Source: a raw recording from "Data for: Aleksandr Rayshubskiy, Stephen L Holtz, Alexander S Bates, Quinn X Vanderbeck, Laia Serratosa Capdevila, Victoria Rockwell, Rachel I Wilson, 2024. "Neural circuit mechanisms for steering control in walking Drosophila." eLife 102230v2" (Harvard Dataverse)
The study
The authors investigate neural circuits for steering in walking Drosophila. This deposit holds 177 two-photon trials of the central complex, from four experimental and four control flies.

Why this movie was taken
It is one of many trials, not chosen for its content, apparently collected to test the effect of stimulating P-EN1 neurons on E-PG compass neurons. Experimental fly 17, trial 23; from file labels (inferred), E-PG neurons express the calcium indicator GCaMP6f and P-EN1 neurons the ATP-gated channel P2X2. Controls lack the P-EN1 driver. The fly is probably tethered on a ball; walking is not shown. Top: green, inferred GCaMP6f; magenta, red detector, source unknown. Bottom: green dF/F of the same field, black-red-yellow-white for 0 to 2.4, relative to each pixel's 20th percentile. The neuropil is not named and may extend out of the field. Inferred pump puffs (presumably ATP; dose and site unrecorded) at 14.0, 25.6 and 47.1 s. 250 frames, 0.2421 s each, 60.5 s in all; no scale. Each frame averages 3 volumes of 16 planes, so depths overlap. Spatially smoothed, no motion correction: brain movement can change dF/F.

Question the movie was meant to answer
Does the level or location of green signal change over the trial, and does any change relate to the puff times?

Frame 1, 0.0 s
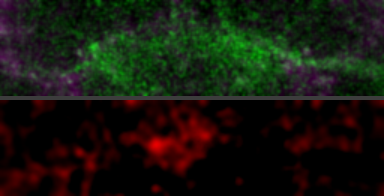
E-PG neurons are the fly's compass cells. In other work, each links a wedge of the ellipsoid body to a glomerulus of the protocerebral bridge and sends an axon to the gall, and the population holds a local "bump" of activity that tracks heading [PMC5440168]. Recurrent excitation and broad inhibition keep the bump compact. P-EN1 neurons receive E-PG input in the bridge along with turning signals, and project back to the ellipsoid body with an offset, so unequal P-EN1 activity on the two sides pushes the bump around as the fly turns. Here, P-EN1 cells presumably carry P2X2, which ATP opens to depolarize them; GCaMP6f in E-PG neurons would report whether the compass then shifts. Flies lack native P2X receptors, so a driver-dependent response would point to P-EN1.

The first puff is 14 s away, so this is spontaneous activity. E-PG processes form an arch around a darker centre, probably the ellipsoid body ring with its lower part cropped off, though the neuropil is unconfirmed; the tract leaving one side would then be E-PG axons, perhaps bound for the gall. Calcium is modestly raised above its own baseline in a patch near the middle of the arch, while the brighter flank beside it is near baseline, so raw brightness there probably reflects dense processes or indicator more than firing. The patch could be part of a bump, but noise, overlapping depths and brain movement make one frame insufficient to decide.

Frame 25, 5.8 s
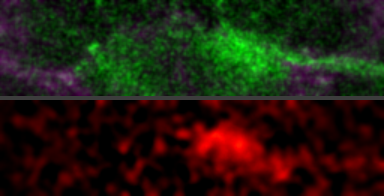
E-PG activity is already shifting and changing strength well before the first puff, so P2X2 stimulation cannot explain it. Within about a second, the raised calcium moves from mid-arch onto the neighbouring flank. It then fades, leaving only weak, scattered elevation, some of it toward the opposite flank, until about 4 s. It rebuilds on the first flank, and by 5.8 s that patch is broader and the raw GCaMP6f signal has brightened there too. The bright spot and fibre tract at the edges hold nearly still, so brain movement is an unlikely main cause.

A compact patch that moves and returns is what a heading bump would do as the fly turns. During the dim phase the bump may have left the imaged part of the neuropil, or weakened, as E-PG bumps can when flies stand still in other work; without walking data I can't choose. Any puff effect must exceed these spontaneous shifts.

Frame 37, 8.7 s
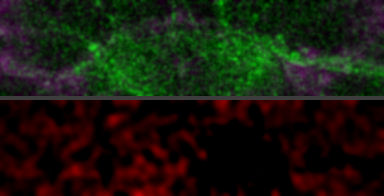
The E-PG neurons on the active flank reach a spontaneous peak and then fall quiet, still more than 5 s before the first puff. At 6.3 s, calcium at the patch core is about double its baseline or more. Within half a second most of this is gone, fast enough for GCaMP6f to be following a sharp drop in firing. A weak remnant lingers on the midline side of the patch until 8.3 s. By 8.7 s the whole flank sits at or below baseline, while the opposite flank is faintly and patchily raised. Tracts and landmarks barely move, so the drop looks neural.

The bump has probably moved away, leaving this flank under the circuit's broad inhibition. Its destination is unclear, because no compact new patch appears; it may be out of the field, or the bump may have weakened. Only one patch is ever active at a time. In the bridge, E-PG activity appears as a bump on each side [PMC5440168], so this supports reading the arch as a cropped ellipsoid body.

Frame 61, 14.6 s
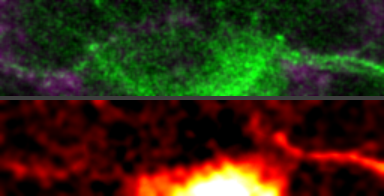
The puff is followed by the strongest E-PG response so far, in a new place. Before it, the compass had already moved on its own: from 9.0 s a compact patch of raised calcium lights the flank opposite the silent one, only a frame after that flank looked almost quiet, and peaks near 9.5 s. My doubt about the bump's destination is thus largely settled: it probably crossed flanks rather than simply weakening. The patch fades over about 4 s, then recovers near the cropped edge by 13.8 s.

At 14.1 s this activity reaches along the cropped edge toward the midline. By 14.3 s the response is already strong on the previously quiet flank, and at 14.6 s calcium along its edge exceeds 2.4 times baseline above baseline. The upper part of the recently active flank dims, but its edge stays raised. Probably ATP-driven P-EN1 cells excite a fixed group of E-PG neurons, while broad inhibition begins to weaken the old bump. The adjoining tract also brightens. It did so weakly with this flank's bumps at 0.7 and 6.3 s but not with the opposite bump, so it probably carries these cells' axons; the background tissue does not measurably shift sideways. One response cannot exclude coincidence.

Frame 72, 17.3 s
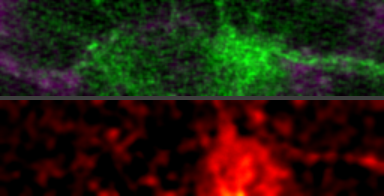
The evoked E-PG activity collapses from its peak and settles into a weaker, more compact bump on the flank that was quiet before the puff, and the older activity on the opposite flank disappears. Calcium along the cropped edge stays at its maximum until 15.1 s, then falls sharply by 15.6 s. The opposite flank's edge stays raised until 15.6 s and is at background by 16.3 s; the midline part goes with it. The patch left on this flank outlasts GCaMP6f's usual sub-second decay, so the cells there are probably still firing. By 17.3 s the activity has spread from the edge up through the flank, whose upper part had sat near or below baseline during the peak.

This fits a brief P-EN1 drive, after which recurrent excitation and broad inhibition sharpen the activity into one bump at a new position. That the old bump lasts about 2 s beside the new one suggests competition between two active sites rather than an instant takeover. The later spread could be the bump moving again as the fly turns; it is no faster than the spontaneous shifts. The tract dims together with the patch, as axons of the same cells would.

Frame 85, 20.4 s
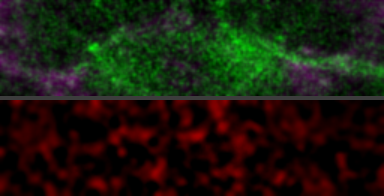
The E-PG bump that followed the first puff moves up the flank, re-strengthens briefly and then dies away, leaving the visible neuropil quiet about six seconds after the puff. Calcium near the edge falls from 17.3 s, and the whole patch dims by 17.9 s. At 18.5–18.7 s the middle and upper flank brighten again to about their 17.3 s level while the edge keeps fading, so the activity is moving as well as weakening. It is only modestly raised by 19.2 s, and the last remnant is lost in the background flicker by about 20 s. GCaMP6f clears faster than this, so the cells probably fired progressively less rather than stopping at once, unlike the abrupt fall before 8.7 s. The flank's raw signal stays fairly bright, again pointing to dense processes there.

No compact patch replaces the bump on the other flank, so either recurrent excitation is no longer sustaining it or it has moved beyond the cropped edge. The background tissue holds still, so movement is an unlikely main cause. Any P-EN1 effect on visible activity was therefore temporary, and spontaneous change could also have ended it. If the quiet lasts, the puff at 25.6 s will be easier to read.

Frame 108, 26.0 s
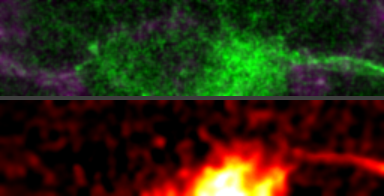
The second puff is followed by the same kind of E-PG response as the first, on the same flank, which makes coincidence less likely. The quiet was not unbroken. The flank fell below baseline at 21.4 s; one frame later a weak patch rose near its cropped edge and by 22.1 s it had spread to the middle and upper flank, where it wavered until about 23.5 s. By 24.3 s only faint activity lay at the midline and toward the opposite flank, as a weak, drifting bump might leave. At 25.5 s a weak patch reappeared on the upper flank, just before the puff.

At 25.8 s raised calcium reaches down to the edge, and at 26.0 s, about 0.4 s after the inferred puff, calcium at the cropped edge exceeds 2.4 times baseline above baseline, and raw GCaMP6f brightens. Because the site repeats despite different preceding activity, ATP probably reaches the same P-EN1 cells each time, and they deliver a fixed-position drive that overrides the existing bump. The tract again brightens along the same strand as after the first puff, probably axons of the driven E-PG cells. The background tissue does not shift sideways, so gross movement is an unlikely cause, although a puff could still act without P-EN1; only driver-less controls can test that.

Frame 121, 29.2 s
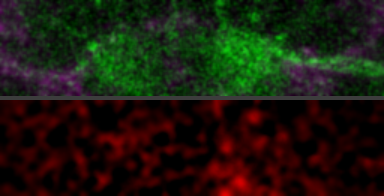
The second evoked response runs through the same order as the first: a strong peak at the cropped edge, a shift up the flank, then loss. E-PG calcium is broadest at 26.5 s, reaching the midline, and is still maximal at the edge at 27.0 s while the upper flank stays near baseline. It drops by 27.7 s, occupies the flank's middle and upper parts by 28.2 s, and is almost gone by 29.2 s, about 3.6 s after the inferred puff versus six for the first.

Probably the P-EN1 drive ends and the compass network briefly carries the activity onward. The repeated upward shift makes my earlier explanation, a chance turn by the fly, less likely. Spots at the tract's entry brighten at 26.5–27.0 s, as they did after the first puff, and then dim with the edge activity, so they are probably neurites of the driven E-PG cells. The background tissue stays in place throughout, so both the peak and the tail are probably neural, although a small change in depth cannot be ruled out.

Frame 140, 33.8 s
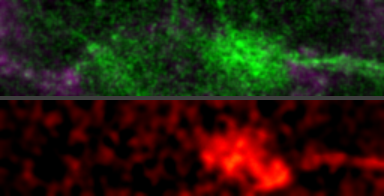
The E-PG neurons build a strong bump with no puff, about eight seconds after the second one, on the same flank that responded to both puffs. Weak calcium lingers near the cropped edge from 29.2 to 31.6 s, then strengthens there by 32.3 s and broadens by 33.0 s. By 33.8 s it occupies the middle of the flank at roughly twice baseline and has left most of the edge except toward the tract side.

Most likely a bump was sitting largely outside the field and has moved into view, perhaps as the fly turned. This weakens my earlier reading of the upward shift as part of the puff response, since the compass makes the same move without one. What still sets the puff responses apart is their abrupt onset and larger peak. The brain does shift slightly sideways at 32.8–33.0 s, perhaps because the fly moved, but it has settled by 33.3 s while the patch goes on growing and moving, so movement is an unlikely cause of the bump. The tract brightens with the patch, as axons of the same cells would.

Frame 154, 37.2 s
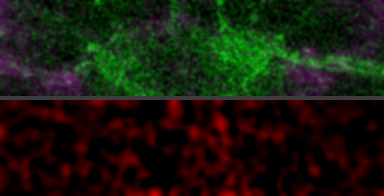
The E-PG bump that arose without a puff strengthens, wavers along the flank and then disappears, showing again that the compass circuit makes and loses strong activity on its own. Calcium peaks at 34.0 s in the flank's middle and upper part, at about 2.7 times baseline, dims by 34.7 s, then recovers on the upper, midline side by 35.0 s. By 36.0 s a weaker patch again stretches back toward the tract side; a faint midline-side remnant follows at 36.7 s, and by 37.2 s only background flicker is left.

The back-and-forth is what small turns could do to a bump, although uneven fading could look similar. Broad inhibition may have taken over, or the bump may have left the field; no opposite patch shows where it went. This peak stays below both puff responses, so amplitude and abrupt onset still separate them. The tract's signal fades alongside, as axons of the same cells would, and the background tissue holds still.

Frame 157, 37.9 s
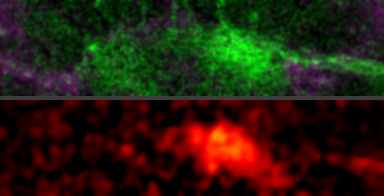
The E-PG bump comes back on the same flank within about half a second, some 12 s after the second puff, so this is again the compass circuit's own activity. Only flicker is present at 37.4 s. A weak patch covers the midline-side and middle flank at 37.7 s, and by 37.9 s calcium there is more than double its baseline, with a fainter tail toward the tract side and brighter raw GCaMP6f. The patch strengthens largely in place rather than sliding in from the cropped edge, so recurrent excitation probably rekindled a weakened bump, although a fast jump from out of view is possible.

This corrects my earlier claim that abrupt onset sets the puff responses apart; their larger peak and edge location still do. The tract's signal rises with the patch, as at 34.0 s, so its brightening needs no puff and probably reports the same cells' axons. The background tissue does not shift, so the sudden onset is not a movement effect. Perhaps the fly began walking or turning, which could strengthen the bump, but walking is not shown.

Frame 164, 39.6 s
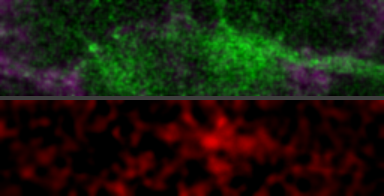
The compass circuit reaches its strongest activity without a puff so far, then loses most of it within about a second. E-PG calcium at the core of the upper, midline-side flank peaks at 38.1 s, more than 2 times baseline above baseline, and stays high at 38.4 s. It is below half the peak by 38.9 s, a drop near GCaMP6f's own decay speed, so firing probably fell sharply. A narrower patch at the midline side then recovers to about 1.3 times baseline above baseline by 39.4 s and sinks toward background at 39.6 s.

Growth and decay largely in place suggest that a bump's strength is changing, perhaps as recurrent excitation gives way to inhibition; no opposite patch shows it crossing over. At its core this peak comes close to the puff responses, but those exceeded the display's top value, and the area above twice baseline above baseline was at least six times larger. Extent, edge location and repeated timing therefore still separate them better than core amplitude. The background tissue holds still, so movement is an unlikely cause.

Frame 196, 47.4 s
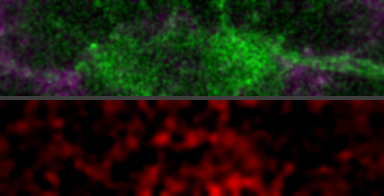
The E-PG bump pulses on the same flank for several seconds, and the first sign of a third puff response may now be appearing. Weak calcium spans the midline and upper flank at 40.8 s. Stronger patches then rise on the upper and middle flank near 41.5, 42.5, 44.9 and 46.4 s, reaching about 1.0–1.4 times baseline above baseline, and between them the flank falls almost to flicker at 42.0, 43.7 and 45.7 s. The position changes little, so recurrent excitation seems to keep rekindling a bump at one heading that it cannot hold steadily, perhaps because the fly turned little.

At 47.4 s, about 0.3 s after the inferred puff, the patch toward the midline and upper flank has weakened, and calcium rises weakly at the cropped edge, where both earlier responses began; raw GCaMP6f brightens in the lower flank. The background tissue has not shifted. However, the rise is far below the earlier peaks and within spontaneous levels. P-EN1 drive may just be starting, and this frame alone cannot show it.

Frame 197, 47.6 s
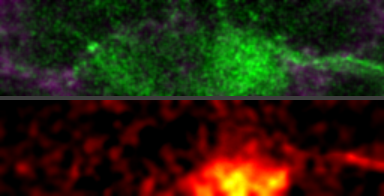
The E-PG neurons now give a clear third response, in the same place as the first two. Within one frame, about 0.5 s after the inferred puff, calcium at the cropped edge of this flank climbs from a weak rise to roughly 1.5–1.8 times baseline above baseline, and raw GCaMP6f brightens there. The weak activity near the midline fades. So the 47.4 s rise was probably the start of this response.

Three puffs, each with different preceding activity, have now been followed within about 0.6 s by a rise at this edge, so chance is unlikely. P-EN1 cells probably drive the same E-PG processes each time, while broad inhibition weakens activity nearer the midline. The tract brightens along the same strand as after the earlier puffs, consistent with axons of the driven cells. The background tissue stays in place, so sideways movement does not explain the response; driver-less controls are still needed to show that it depends on P-EN1.

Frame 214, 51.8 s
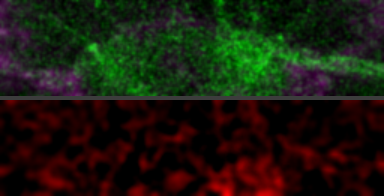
The third E-PG response follows the course of the first two: a strong peak at the cropped edge, a weaker patch farther up the flank, then near loss. Calcium at the edge reaches about 2.4 times baseline above baseline at 47.9–48.4 s, about a second after the inferred puff, and most is gone by 49.1 s, so the strong drive is again brief. A modest patch persists through 50.3 s and extends up the flank at 50.8–51.0 s. By 51.8 s only a faint signal remains low in the flank.

The tail outlasts GCaMP6f decay, so recurrent excitation probably sustained some firing after P-EN1 drive waned. The upward shift comes roughly 2.5–4 s after each puff, too variable for direct drive; here it might also be a return toward the pre-puff bump position. The tract and its entry point brighten at the peak and dim with it, as neurites of the same cells would, while the background tissue stays in place, so both the peak and the tail are probably neural.

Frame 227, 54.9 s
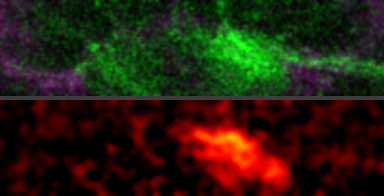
The compass circuit falls quiet after the third response, then switches on a strong E-PG bump again, 7.8 s after the inferred puff. The last weak calcium retreats to the cropped edge by 52.2 s and is nearly lost by 52.7 s, so this tail did not end with the upward move seen after the second puff; my claim that all three responses followed the same course was too strong. A weak patch returns at the edge at 53.0–53.2 s, and by 53.5 s much of the flank is at or below baseline, as if inhibited.

At 54.7 s weak calcium covers the whole flank, from the cropped edge to its upper part. One frame later it has concentrated on the upper, midline-side flank and toward the tract at more than twice baseline, and raw GCaMP6f brightens there too. Recurrent excitation probably rekindled a bump, but the early edge signal also allows one that moved in quickly from outside the field. The delay and the final site away from the edge argue against direct P-EN1 drive. The brain shifts very slightly sideways at 54.9 s, perhaps because the fly moved, but the rise had already begun and such a small shift cannot easily explain a bright, localized patch.

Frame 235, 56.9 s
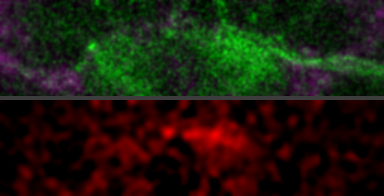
The E-PG bump peaks soon after its return, then weakens in about a second, so the compass circuit again fails to sustain strong activity. At 55.2 s calcium on the upper, midline-side flank reaches about 1.7 times baseline above baseline, in a more compact core. It wavers through 55.9 s, then roughly halves by 56.1 s, near GCaMP6f's own decay speed, so firing probably dropped sharply. By 56.9 s only a weak strip remains toward the midline, and the tract-side end is lost.

Recurrent excitation has probably given way to inhibition. The strip could also be a bump moving toward the midline, but the opposite flank is only faintly and patchily raised, too weak to show a crossing. The cropped edge stays nearly silent throughout, unlike in the puff responses, supporting an internally generated bump. The tract brightens from 55.2 to 55.9 s and fades with the bump, as axons of the same cells would, while the tissue is still during the collapse.

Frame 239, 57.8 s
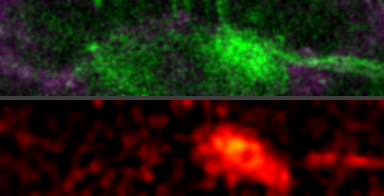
The compass circuit re-ignites its E-PG bump from the weak remnant, about 10 s after the third puff, so direct P-EN1 drive is unlikely. The midline-side strip widens along the upper flank at 57.1 s, and one frame later calcium there reaches about 1.7 times baseline above baseline. The activity dims and narrows at 57.6 s, then by 57.8 s broadens toward the tract side, where its core has also shifted slightly.

Recurrent excitation probably amplified the cells that were still firing, and the later shift could be a small turn. The opposite flank's raw GCaMP6f fades meanwhile, as broad inhibition would predict. Growth from the strip weakens my earlier suggestion that it was a bump leaving across the midline: the bump had weakened but was not lost. The tract brightens most at 57.8 s, when the patch extends toward it, as axons of the newly active cells would; the background tissue does not shift, so movement is an unlikely cause of the broadening.

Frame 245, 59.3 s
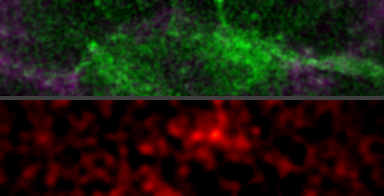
The compass circuit loses its E-PG bump and remakes it closer to the midline within about a second. Calcium on the broad, tract-side patch falls steadily from 57.8 s and is nearly lost in flicker by 58.6 s. One frame later a narrower bump appears on the upper, midline-side flank, and by 59.0 s its core, about 1.5 times baseline above baseline, has moved slightly further toward the midline. By 59.3 s it has lost over a third of this, leaving a weak remnant there.

Recurrent excitation probably rebuilt the bump from cells still weakly active, and a small turn could explain the shift. At almost 12 s after the third puff, direct P-EN1 drive is unlikely. The background tissue does not shift during the loss or the rebound, so movement is a poor explanation for either. The final drop is close to GCaMP6f's decay limit. A fibre above the flank, probably a neurite of these cells because its signal tends to rise with the flank's, is still bright then. No compact patch shows a crossing to the opposite flank.

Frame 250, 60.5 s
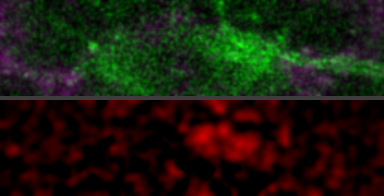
The compass circuit nearly loses its E-PG bump and rebuilds it once more, over 12 s after the third puff, so this is again probably its own activity. Calcium sinks almost to flicker at 59.5 s, then returns at 59.8 s on the same upper, midline-side flank and peaks near 60.0 s at about 1.1 times baseline above baseline. By 60.3 s its core lies closer to the tract side, and a weaker, broader patch remains at the end. Recurrent excitation probably revived cells still weakly active, and a small turn or uneven decay could explain the shift.

Over the trial, E-PG activity changes in level and place without puffs, yet all three puffs precede a rapid rise at the same cropped edge, without measurable sideways movement of the tissue. That favours a brief P-EN1 drive. The opposite flank, active just before the first puff, never again holds a compact bump, but without heading I cannot say whether the compass was lastingly shifted. Driver-less controls remain essential to show that the response depends on P-EN1.

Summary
E-PG compass neurons normally hold a local bump of activity that tracks heading, sustained by recurrent excitation and confined by broad inhibition. P-EN1 neurons can push this bump around, and in other work activating P-ENs excites E-PGs [PMC5440168]. Here the visible neuropil, probably a cropped ellipsoid body, was active before any puff: calcium moved from mid-arch to one flank, peaked at 6.3 s, vanished by 8.7 s, and appeared on the opposite flank at 9.0 s. After the puffs at 14.0, 25.6 and 47.1 s, calcium rose at the same cropped edge, peaking about 0.8–1 s later, while the opposite bump was lost by 16.3 s. The first two responses left weaker activity that ended by about 20 and 29 s; the third had almost faded by 52.7 s. Strong bumps also arose without puffs, peaking at 34.0, 38.1 and 55.2 s, and weaker ones pulsed every one to two seconds or so. Recurrent excitation and inhibition probably produced these cycles, but heading and walking were not visible.

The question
Largely answered for this trial. GCaMP6f signal clearly changes in level and location, and all three puffs precede a rise at one edge within about 0.6 s, despite different preceding activity. The three evoked patterns are nearly identical (spatial correlation 0.94–0.97), and the mean rise is larger than in any of 500 shuffles of puff time. Spontaneous cores come close in level, but the evoked area is at least six times larger. Sideways movement does not explain it: background tissue shifts no more around puffs than at other times, and the tract's brightening tracks E-PG activity on its flank, as axons would. Small depth changes are not excluded. In another trial of this fly and one of fly 19, all ten puffs evoked a similarly fixed-site rise. One driver-less control trial (fly 03) shows no response, but also almost no spontaneous activity. The other (fly 04) shows slower, variable rises after some of its ten puffs, including one large event, so a puff may act without P-EN1. The fast, repeatable response therefore favours brief P-EN1 excitation of E-PG neurons, but these few trials do not prove it.

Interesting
1. The bump collapses and rekindles nearly in place (37.4–46.4 and 54.7–60.5 s). Bump strength may be controlled separately from heading, perhaps by walking state. I am confident of the fluctuations but not their cause. Whole-ellipsoid-body imaging with ball tracking could separate weakening from movement out of view.

2. Activity shifts from the edge up the flank after each puff (17.3, 28.2, 51.0 s). The network may carry the bump onward after P-EN1 drive ends. Confidence is low: timing varies, the third tail retreats, and a similar shift at 33–34 s had no puff. Aligning many trials to puff time and subtracting turns would test it.

3. A compact bump occupied the opposite flank from 9.0 s until the first puff, lingered beside the evoked activity for about 2 s, and never returned. The puff may have lastingly reset the compass by competition between two sites, or the fly may have kept a similar heading. Confidence is low from one trial. Comparing bump position before and after puffs with heading, in driver and control flies, would decide.

